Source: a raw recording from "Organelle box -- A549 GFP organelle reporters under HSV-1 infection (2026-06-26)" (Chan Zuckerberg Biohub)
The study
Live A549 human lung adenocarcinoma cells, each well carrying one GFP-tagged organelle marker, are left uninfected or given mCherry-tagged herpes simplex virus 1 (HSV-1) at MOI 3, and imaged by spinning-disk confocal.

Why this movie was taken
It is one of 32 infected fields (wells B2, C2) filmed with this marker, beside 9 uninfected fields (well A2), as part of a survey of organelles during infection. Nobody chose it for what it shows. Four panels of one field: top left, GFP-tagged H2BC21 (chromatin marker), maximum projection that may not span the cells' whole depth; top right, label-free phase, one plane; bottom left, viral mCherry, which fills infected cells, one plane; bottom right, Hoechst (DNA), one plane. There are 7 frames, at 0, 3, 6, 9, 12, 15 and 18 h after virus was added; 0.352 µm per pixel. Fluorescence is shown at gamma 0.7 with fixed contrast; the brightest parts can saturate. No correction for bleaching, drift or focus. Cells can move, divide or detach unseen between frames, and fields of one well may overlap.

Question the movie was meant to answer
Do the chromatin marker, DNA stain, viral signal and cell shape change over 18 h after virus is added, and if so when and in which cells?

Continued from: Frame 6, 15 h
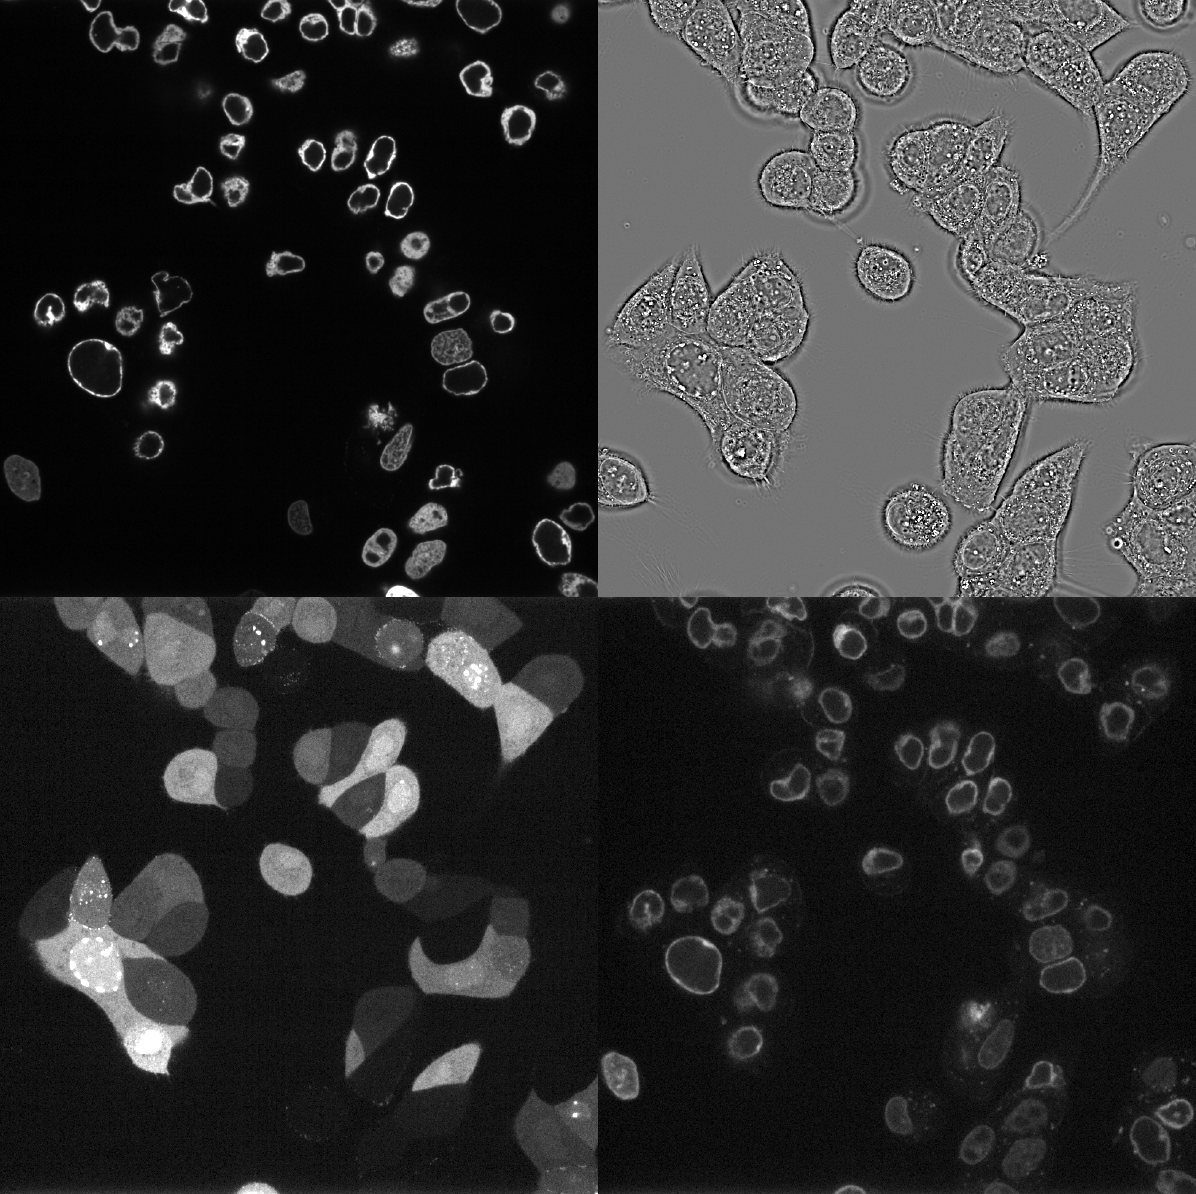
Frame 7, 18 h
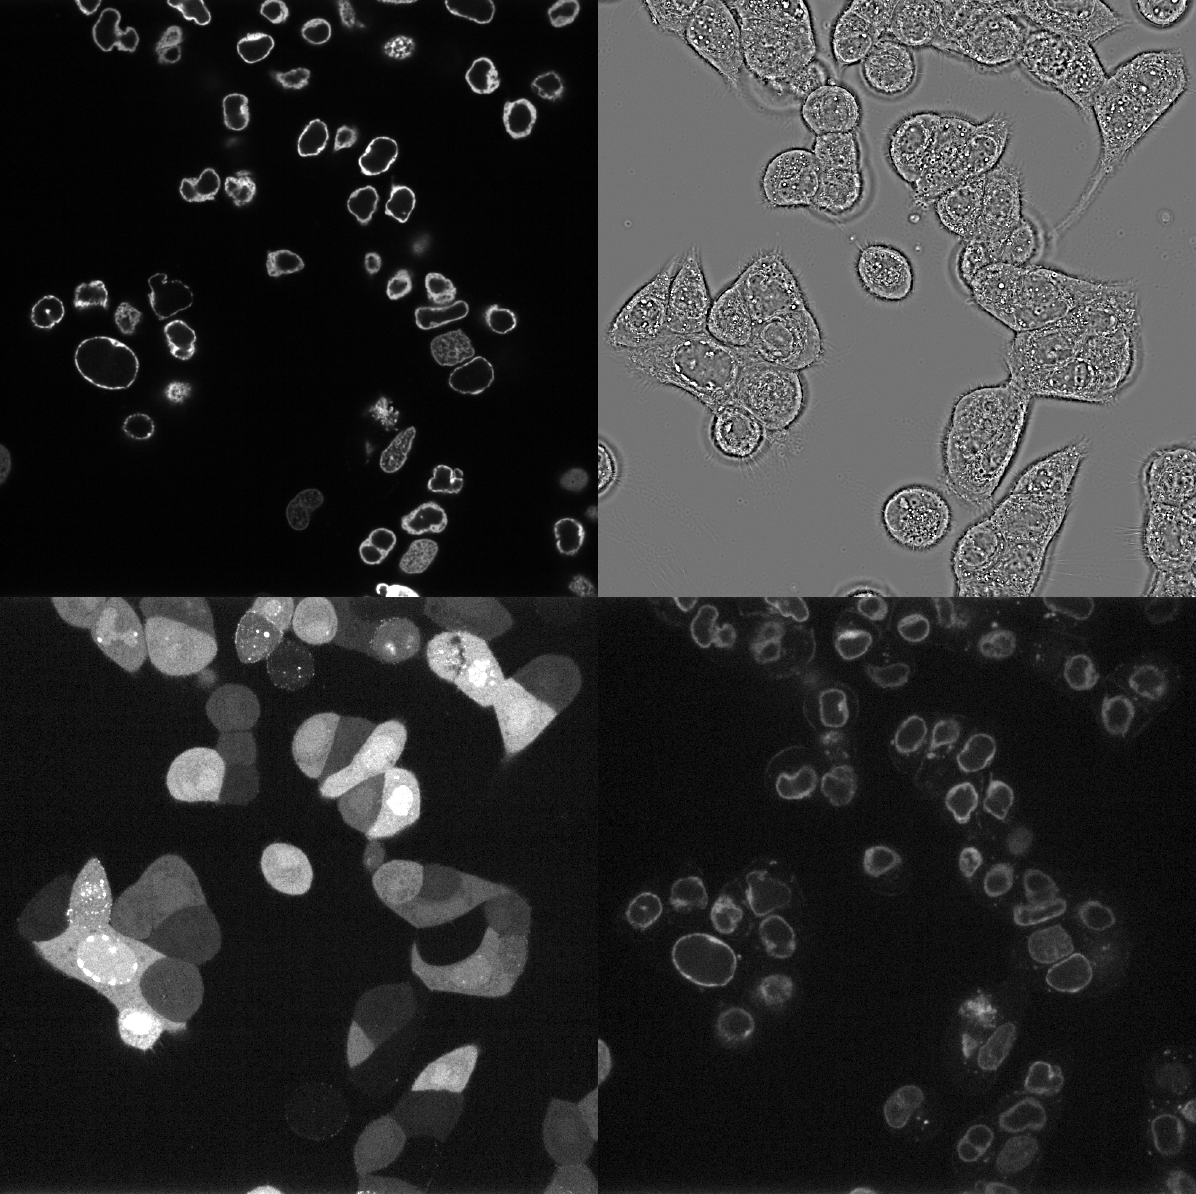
Infection keeps recruiting the late cells. In the lower-right group, the cell whose nucleus was split by a chromatin bar at 15 h has brightened from faint to clear mCherry and keeps its bar. Its mottled neighbour, faintly positive at 15 h, has now hollowed, so in that cell the reporter became visible first. In the right-hand chain, the other barred nucleus now appears to have one elongated clearing, consistent with compartments merging, and mCherry has risen there.

Earlier-infected cells are still concentrating viral protein in their nuclei: one in the upper-right cluster brightens strongly, and the left island's swollen nucleus keeps its peripheral foci, although it is now more oval. In the round cell near the top, diffuse mCherry has risen from a trace and the nucleus has cleared, so its puncta may be its own viral products. The lone rounded cell near the lower-right group also has puncta around its edge but keeps mottled chromatin and only a trace of diffuse mCherry, so its puncta could still be particles from outside.

Response remains uneven. The cell enclosed by a crescent-shaped infected cell stays near background in mCherry, with mottled chromatin, so contact alone hasn't produced clear infection by 18 h. Most infected cells remain attached, with no widespread lysis.

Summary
HSV-1 takes over the nuclei of these A549 cells, and host chromatin moves aside as it does. At 0 h, H2B and Hoechst fill mottled nuclei and viral mCherry is absent. By 3 h, three cells make faint mCherry, and two of them already have hollowing nuclei. At 6 h, about 15 cells are positive, and H2B and Hoechst form matching rims in roughly a dozen nuclei, probably because replication compartments, which no channel labels, are filling the interior; elsewhere H2B is displaced as those compartments enlarge (PMC6832731). mCherry foci are already present inside some nuclei. By 9 h about 30 cells are mCherry-positive. A second set of nuclei hollows by 12 h as faint mCherry appears, brightening by 15 h, and further cells in the right-hand chain and lower-right group follow by 18 h. These may be slow first-round infections or spread from neighbours. One nucleus swells and gathers mCherry foci along its edge. Islands retract and many cells round, including some without mCherry, but most infected cells stay attached, so the culture reaches 18 h without widespread lysis.

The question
Yes for all four in this field, though cell shape cannot be tied to infection cell by cell. H2B and Hoechst move together to the nuclear rim: about a quarter of scored nuclei are hollow at 6 h, half at 9 h and four-fifths at 18 h. mCherry starts at 3 h, is widespread by 9 h and keeps rising. A few cells still have mottled chromatin and little or no mCherry at 18 h. Two uninfected fields develop neither viral mCherry nor lasting chromatin rims. Cells there also spread, from about two-thirds to 90% of the area over 18 h, whereas cover falls here from 75 to 54% and in a second field of this well from 59 to 39%. Retraction therefore goes with virus exposure, although mCherry-dark cells share it, perhaps because they are infected below detection or pulled by neighbours. Hoechst also dims in the uninfected fields, consistent with bleaching or dye loss, so its redistribution is more reliable than its brightness.

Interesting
1. Chromatin clearing and visible mCherry do not come in a fixed order. One cell has a hollow nucleus at 3 h and clear mCherry only at 6 h, and a few hollow nuclei at 6 h have mCherry barely above background. In the upper-right cluster both appear between 9 and 12 h, and one lower-right cell is mCherry-positive at 15 h before it hollows by 18 h. Reporter timing, or variable progress of viral DNA replication, could explain this. I am fairly confident that the order varies, less of the cause; 3 h steps and single-plane mCherry limit it. Staining ICP8 or EdU-labelled viral DNA, with faster imaging, would test it.

2. A cell enclosed by a crescent-shaped infected neighbour keeps mottled chromatin and stays near background in mCherry through 18 h. It may have escaped the inoculum, silenced the viral genome or be responding to interferon. The observation is fairly firm, but it is one cell, and neighbours' glow could hide a trace of signal. Staining for ICP4, viral genomes and interferon-induced proteins, with longer imaging, would separate these.

3. The left island's swollen nucleus grows from about 140 µm² at 3 h to over 300 µm² by 9 h, and carries mCherry foci from 6 h that line its edge from 9 to 18 h. They could be capsid assemblies, a nuclear egress bottleneck or aggregates of tagged protein. The pattern is clear, the identity uncertain. Correlative electron microscopy and capsid or egress-protein staining would identify them; blocking viral DNA replication would test whether swelling depends on it.

